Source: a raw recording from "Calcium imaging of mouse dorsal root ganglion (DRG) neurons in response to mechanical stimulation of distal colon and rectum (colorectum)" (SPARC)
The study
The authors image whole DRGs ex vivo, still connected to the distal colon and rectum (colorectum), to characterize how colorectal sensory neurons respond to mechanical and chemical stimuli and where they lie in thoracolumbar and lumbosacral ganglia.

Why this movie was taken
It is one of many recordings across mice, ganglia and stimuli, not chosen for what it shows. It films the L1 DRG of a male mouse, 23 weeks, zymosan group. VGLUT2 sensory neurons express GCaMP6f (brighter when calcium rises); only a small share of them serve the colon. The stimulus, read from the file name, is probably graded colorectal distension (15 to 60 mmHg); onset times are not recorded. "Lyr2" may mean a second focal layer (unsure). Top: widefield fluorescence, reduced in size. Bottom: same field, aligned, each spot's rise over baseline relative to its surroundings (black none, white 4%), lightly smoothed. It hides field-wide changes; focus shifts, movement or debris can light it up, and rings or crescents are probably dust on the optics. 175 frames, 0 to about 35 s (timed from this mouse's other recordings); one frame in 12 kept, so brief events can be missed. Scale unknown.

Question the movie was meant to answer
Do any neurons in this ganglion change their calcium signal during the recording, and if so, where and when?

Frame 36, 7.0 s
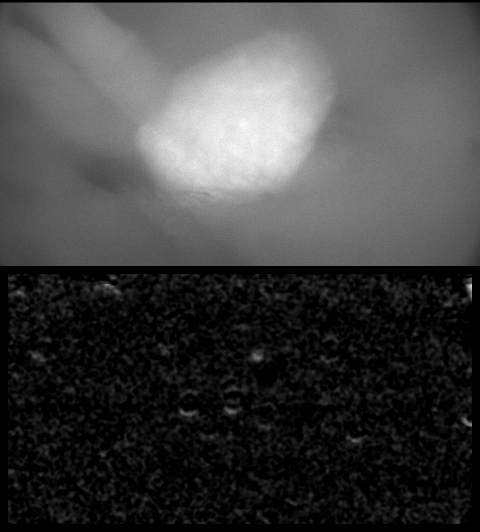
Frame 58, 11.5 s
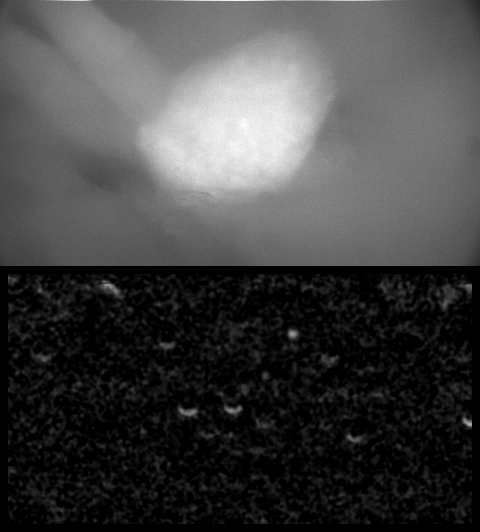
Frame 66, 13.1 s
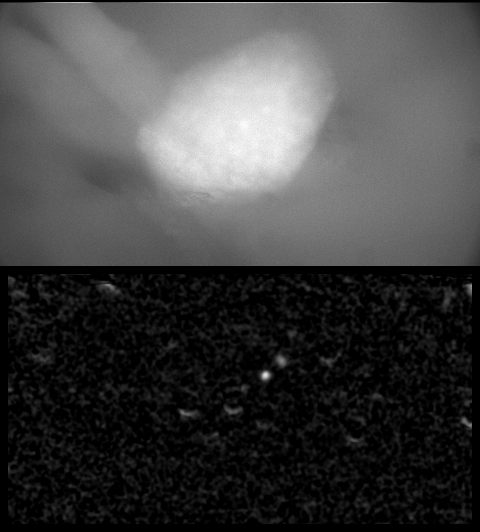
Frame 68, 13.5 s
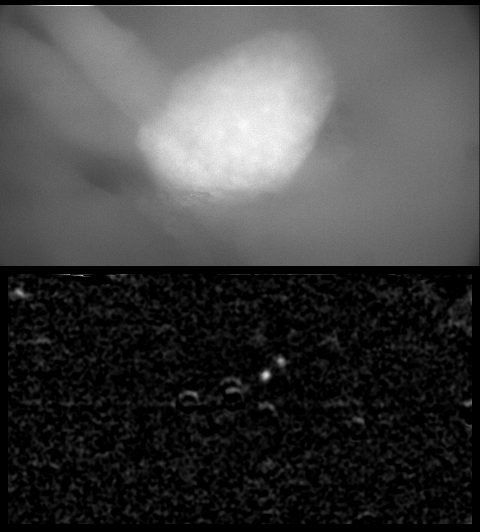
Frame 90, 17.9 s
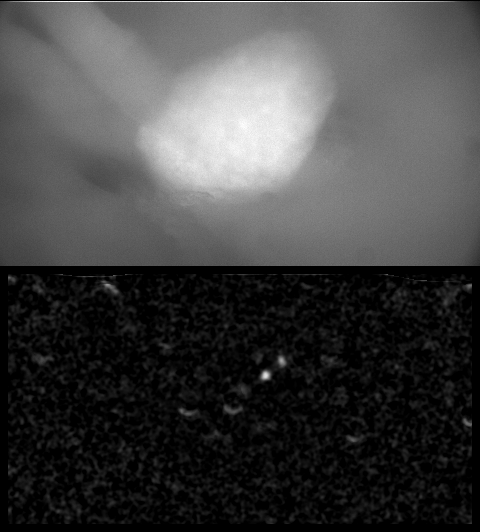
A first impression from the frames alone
Tissue movement forms a four-step staircase that could supply the missing stimulus times. The frames show four abrupt shifts near 6.5, 13.0, 19.5 and 25.9 s, each held for nearly 5 s, larger than the last and followed by return to the same rest position. Published distension protocols in a similar preparation use ascending 5 s steps, and the file name suggests 15 to 60 mmHg. Inference: the ganglion is acting as an unintended force or pressure sensor through its nerve. This matters because onset times are not recorded, and because traction itself could stimulate axons or somata and be mistaken for a colonic response.

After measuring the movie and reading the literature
Ganglion shifts in steps as colon is inflated
In two of four recordings labelled as gut inflation, the whole ganglion shifts in four growing steps and slides back each time, a known nuisance that only roughly shows when inflation happened because some expected steps leave no mark.

What cannot be tested comes first: there is no pressure log, no stimulus-free recording and no cut-nerve control, so the cause of the movement is inferred.

When a hollow organ still attached to its ganglion is inflated, joined tissue can be dragged along. In this movie 4 of 4 steps are seen. The deposited frames were already registered, so the ganglion looks still; the motion shows in the blank top edge and in dust, fixed to the optics, that slides. The edge rises at 6.6, 13.0, 19.4 and 25.8 s to about 3-4, 5.5, 8 and 13 px, holds for roughly 5 s and returns to within about 1 px. Dust matching follows it, though weakly or 1-2 px high, and one version is ambiguous after the last release. Thinning to one frame in 12 cannot create holds this long.

The full staircase appears in 2 of 4 distension movies and 0 of 2 shear movies; 14 of 16 expected distension steps fall on schedule. Three of those four movies are one ganglion. In Lyr1_2d, unregistered, the tissue itself moves up to 9 px past still dust. This fits the published 15, 30, 45, 60 mmHg protocol of 5 s steps. Distension is about 90% likely as the cause.

Several results limit the proposed stimulus clock. Lyr1_2d lacks the step expected at 9.2 s (at most 0.1 px). In the L6 ganglion the third step is weak and about 2.3 s late. One shear movie moves about as much as the smaller steps, so movement alone does not identify distension. Step size differs between recordings of one ganglion, so it is not a pressure gauge. The force path is untested: nerve, ganglion and background move nearly together and mostly vertically.

The idea that pulling excites neurons is not supported, but not excluded. Calcium onsets near a step start number 2 of 7 here, 0 of 8 in Lyr1_4d and 7 of 21 in Lyr1_2d, 9 of 36 overall against about 16% by chance. The Lyr1_2d excess would also come from colon-responsive neurons, and 3 of its 7 occur at the step with no visible motion. One cell here brightens at about 4.4 s, before any shift.

The nearest paper, PMC7991386, already reports usually over 30 µm of movement, up to 50 µm and 2 degrees at 60 mmHg, and its Fig. 3C, by caption, plots the shifts in a distension protocol (figure not seen). What is left is an imperfect practical re-use of a known artefact, not new biology. Hence the low score.

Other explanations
(a) Chamber, fluid-level or valve recoil moving the whole field without pulling on the nerve: about 25% as the mechanical path, still tied to the valves. For: near-rigid motion including background. Against: sustained holds with creep and growth by step. (b) Registration or padding error with no real movement: under 2%; raw tissue moves up to 9 px in Lyr1_2d. (c) Spontaneous contraction: under 3%; spacing is fixed across recordings. (d) Traction itself exciting neurons or axons: not supported, about 10%, not excluded. Automatic onsets fell within -0.4 to +1.0 s of a step start in 2 of 7 (this movie), 0 of 8 (Lyr1_4d) and 7 of 21 (Lyr1_2d, counting the extrapolated step), 9 of 36 in all against about 16% (5.8) by chance. The Lyr1_2d share is above chance, as colon-responsive neurons would also give. Three of its 7 fall at the step without visible motion, which weakly favours pressure delivered without traction. Spots were hand-picked and onsets within a cell are not independent.

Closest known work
PMC7991386 (opened) is the nearest: same preparation and stimulus, shift measured frame by frame, plotted and corrected. Left as new: only the practical idea of using the shift to date stimuli, and that it misses or misplaces 2 of 16 expected steps here. PMC6513768 (opened, keyword passages): same lab, same 5 s steps, says DRG translation must be at most a few microns; no displacement trace seen. PMC7313462 (abstract only): Piezo1 in DRG neurons makes traction sensitivity conceivable; traction not tested. PMC6625980 (abstract only): mount to reduce spinal movement in awake DRG imaging.

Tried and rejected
Tissue phase correlation shows no staircase in this movie because the deposit is registered; the same measurement finds large steps in unregistered Lyr1_2d. The first L6 side-pad trace was meaningless (second panel included); redone on the left panel in three column groups. The dust template from this movie failed in Lyr1_4d and Lyr1_3s-S (r at most 0.08), so it says nothing about either. Blocks locked on dust were not read. Automatic peaks were mostly dust. Sharpness falls slightly by step (0.00644 to 0.00613) with mean intensity (194.3 to 192.3), mixed with bleaching; a focus shift is possible, not shown. Raw data: our one-in-12 excerpting and 5-frame-per-second sampling cannot create steps held for 23 or more kept frames, but hides events under about 0.2 s. Padding comes from the authors' registration and is in the deposited frames; the bottom panel's own alignment was not used for the measurement. Crescents and step-locked bottom-panel spots are products of registration over fixed dust.

